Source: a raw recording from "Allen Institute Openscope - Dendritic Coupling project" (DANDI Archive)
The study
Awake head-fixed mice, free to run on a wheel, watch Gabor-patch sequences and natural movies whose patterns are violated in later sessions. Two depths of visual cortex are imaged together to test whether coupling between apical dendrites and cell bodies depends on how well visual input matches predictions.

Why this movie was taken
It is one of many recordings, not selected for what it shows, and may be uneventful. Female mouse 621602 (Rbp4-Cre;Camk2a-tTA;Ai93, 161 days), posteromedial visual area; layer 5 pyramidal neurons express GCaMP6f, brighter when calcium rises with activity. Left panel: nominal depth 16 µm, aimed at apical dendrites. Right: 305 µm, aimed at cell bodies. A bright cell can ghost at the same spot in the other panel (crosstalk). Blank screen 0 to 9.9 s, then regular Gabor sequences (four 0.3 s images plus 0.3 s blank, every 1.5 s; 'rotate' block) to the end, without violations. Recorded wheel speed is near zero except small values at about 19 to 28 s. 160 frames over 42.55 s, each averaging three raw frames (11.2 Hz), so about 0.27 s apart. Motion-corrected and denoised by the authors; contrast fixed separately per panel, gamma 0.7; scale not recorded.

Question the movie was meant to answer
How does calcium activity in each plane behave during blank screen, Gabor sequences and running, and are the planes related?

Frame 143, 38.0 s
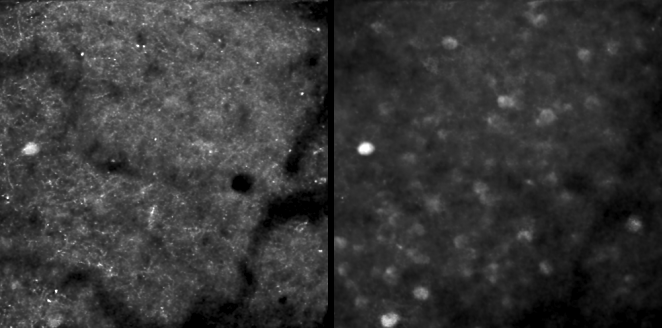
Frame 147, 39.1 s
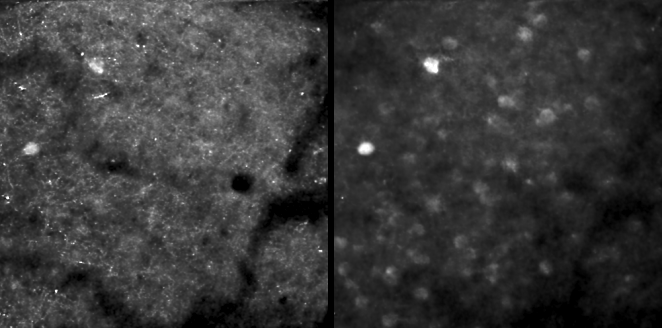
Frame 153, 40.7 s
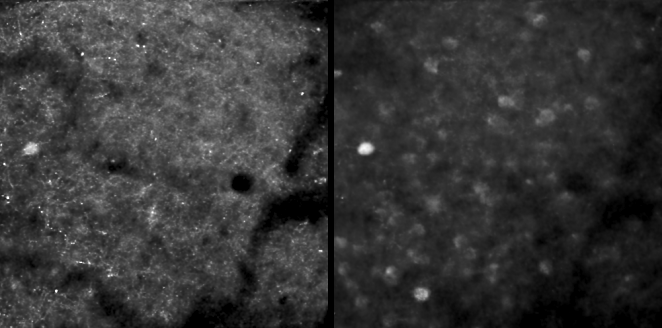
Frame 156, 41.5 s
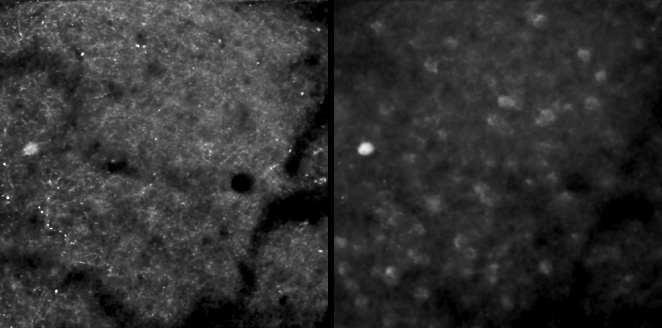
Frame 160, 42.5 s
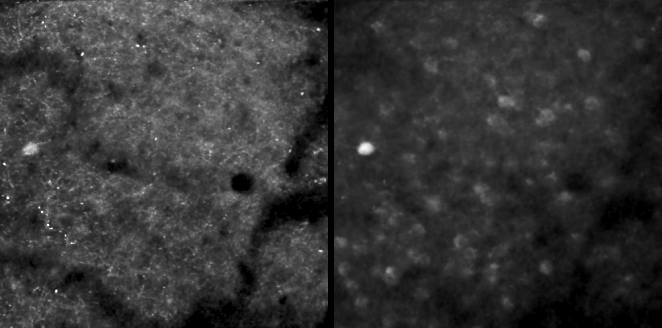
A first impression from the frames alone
One tuft segment and one soma fire together twice, while weaker somatic rises leave the segment dark. The segment lights with the same lower soma at 38.0 to 38.3 s and again at 40.4 to 40.7 s, and both clear by 41.5 s. The other cells of the 38.0 s cluster stay quiet the second time. According to the notes, weaker rises of this soma at 25.2 and 32.1 s left the segment dark. Strong bursts invading the tuft while weak ones fail on the way is known for layer 5 neurons, so amplitude-dependent coupling in one cell is plausible. Two events cannot exclude shared input.

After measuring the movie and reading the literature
Surface branch joins one deep cell's strong events
In an awake mouse, a thin branch near the brain surface lit up both times one deep nerve cell fired strongly and showed no clear response of its own to that cell's two weaker events, a pattern already described for this cell type.

What cannot be shown comes first. No trunk, z-stack or full session was available, so whether this branch belongs to this soma is inferred. The repeat session, which should have decided it, came out ambiguous.

Layer 5 pyramidal cells send an apical dendrite to the brain surface. The first reader proposed that one tuft segment joins a soma's strong events and not its weak ones.

The co-firing is real: 2 of 2 strong events of the soma at (87,293) are matched by the segment 103 px away, and these are the segment's only events above 9 MAD. The two images of the segment correlate 0.88. Crosstalk is excluded, since the soma's ghost lies elsewhere. Six superficial patches, not one, repeat against a chance mean of 0.1, and only this deep soma repeats. Against this, a pairwise screen found no more matched soma-branch pairs in this movie than shuffling allows (2; null mean 0.63, maximum 3), and synchrony across the field is common. I put same-cell identity at about 75%.

The failure at weak events is less firm. They have 23-31% of the strong amplitude and the same soma footprint. With local background subtracted, the segment does not follow either. Without subtraction, the later event still falls short, but the earlier one, during a broad brightening of the layer, does not (0.08-0.09 against 0.10-0.11 predicted). So 1 of 2 weak events is robust.

Five days later the same field and soma were recorded again. A strong event again coincided with a dozen lit patches, and these were silent at weak events. But several neighbours fired too. Five patches follow another soma, and the early group as a whole fits a third soma better. Three small patches favour this cell and respond at about a fifth to a quarter of the linear prediction. That is suggestive only, and the original segment position was dark.

Could the processing produce it? Averaging three frames cannot create the spatially reproducible co-firing. Denoising, averaging, indicator non-linearity and background correction could shrink weak tuft signals, and a 43 s excerpt gives only four events. No injection through the denoiser was possible.

The pattern is not new in kind. Francioni et al. 2019 (PMC6974354) found in V1 that about 40% of layer 5 somatic transients are lost toward the tuft in an amplitude-dependent way. What is left is a single unreconstructed example in area PM, for this one cell only. The mechanism, spike-burst invasion or tuft calcium spike, and its direction are untested. No paper reporting these recordings was found. A full-session analysis with traced trunks would settle it.

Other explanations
(1) Different cells with shared input, or a parent soma out of view, about 20-25%. For: shared timing is common (pairs r>0.8: 90 vs 22.8 in shuffles), and a two-strong-event screen gave only 2 pairs in the main movie against a null mean of 0.63, max 3, so this pairing alone is not above chance. Against: other somata of event 1 do not repeat at event 2, and several patches repeat.
(2) Crosstalk or axial blur, under 2%: ghost lies at the soma's own coordinates.
(3) Detection limit, authors' denoising or indicator non-linearity creating the 'failure', about 20%. Linear prediction is about 2.5-4 SD above observation with local subtraction, but not for raw frame 95. An injected-signal test through the denoiser could not be run.
(4) Weak rises not from this soma, about 5%; footprints match.
(5) Repeat session: patches belong to other cells. Largely true. Five late patches (431 of 750 px) follow soma (68,240), including its second event at frame 41 (0.187). The six early ones as a group (0.62, 1.01, 0.36 at frames 30-32) fit soma (133,317) (3.03, 4.75, 2.40) better than this soma (0.5, 4.6, 4.3), though they stay dark (0.013) when (133,317) fires at frame 160.

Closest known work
PMC6974354 (Francioni et al. 2019; passages opened) is nearest: V1 layer 5, GCaMP6s/6f. Same: tuft-wide correlated events, almost all tuft events seen in the soma, about 40% of somatic events lost toward the tuft in an amplitude- and distance-dependent way (the Figure 3C caption describes this amplitude dependence); ex vivo distal signals only above about 50 Hz. Differs: sparse labelling, reconstructed cells, planes 170 um apart and semi-simultaneous. Left as new: one unreconstructed example, in area PM, with simultaneous planes nominally about 290 um apart.
PMC6821494 (Kerlin et al. 2019; abstract only): motor cortex, most dendritic events coincide with global events.
PMC10860604 (passages opened): soma and tuft not in the same neurons; cites coupling as context-dependent.
PMC13537764 (passages only): frontal layer 5 somata versus tufts; passages seen did not report this.
Beaulieu-Laroche 2019: known here only as cited in PMC6974354 and PMC10860604.

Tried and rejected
My first reading of rec_15983576 as a clean repeat (pooled patches 0.00 vs 0.19-0.23 predicted) is withdrawn: those patches mostly belong to, or fit better, other somata. The global correlation screen exceeds shuffles in five movies but its top pairs are up to 311 px apart, so it shows shared timing, not identity. The first mismatched-pair null used an SD that contained the events tested; replaced by a MAD version. Cross-movie amplitude screen (repeated with a null): 16 pairs in all vs 2.6 by shuffle (95th percentile 5.05), but 7 come from one soma in rec_15985354; main 2 vs 0.63, rec_15983576 2 vs 0.85, rec_15983491 3 vs 0.20, rec_15984898 2 vs 0.60, rec_15985693 none. Most tuft/soma ratios at weak events are below 0.4, but 8.16 and 2.27 also occur, and wrongly matched pairs would also give low ratios, so it does not establish amplitude dependence. Far-field control patches in rec_15983576 were mixed.

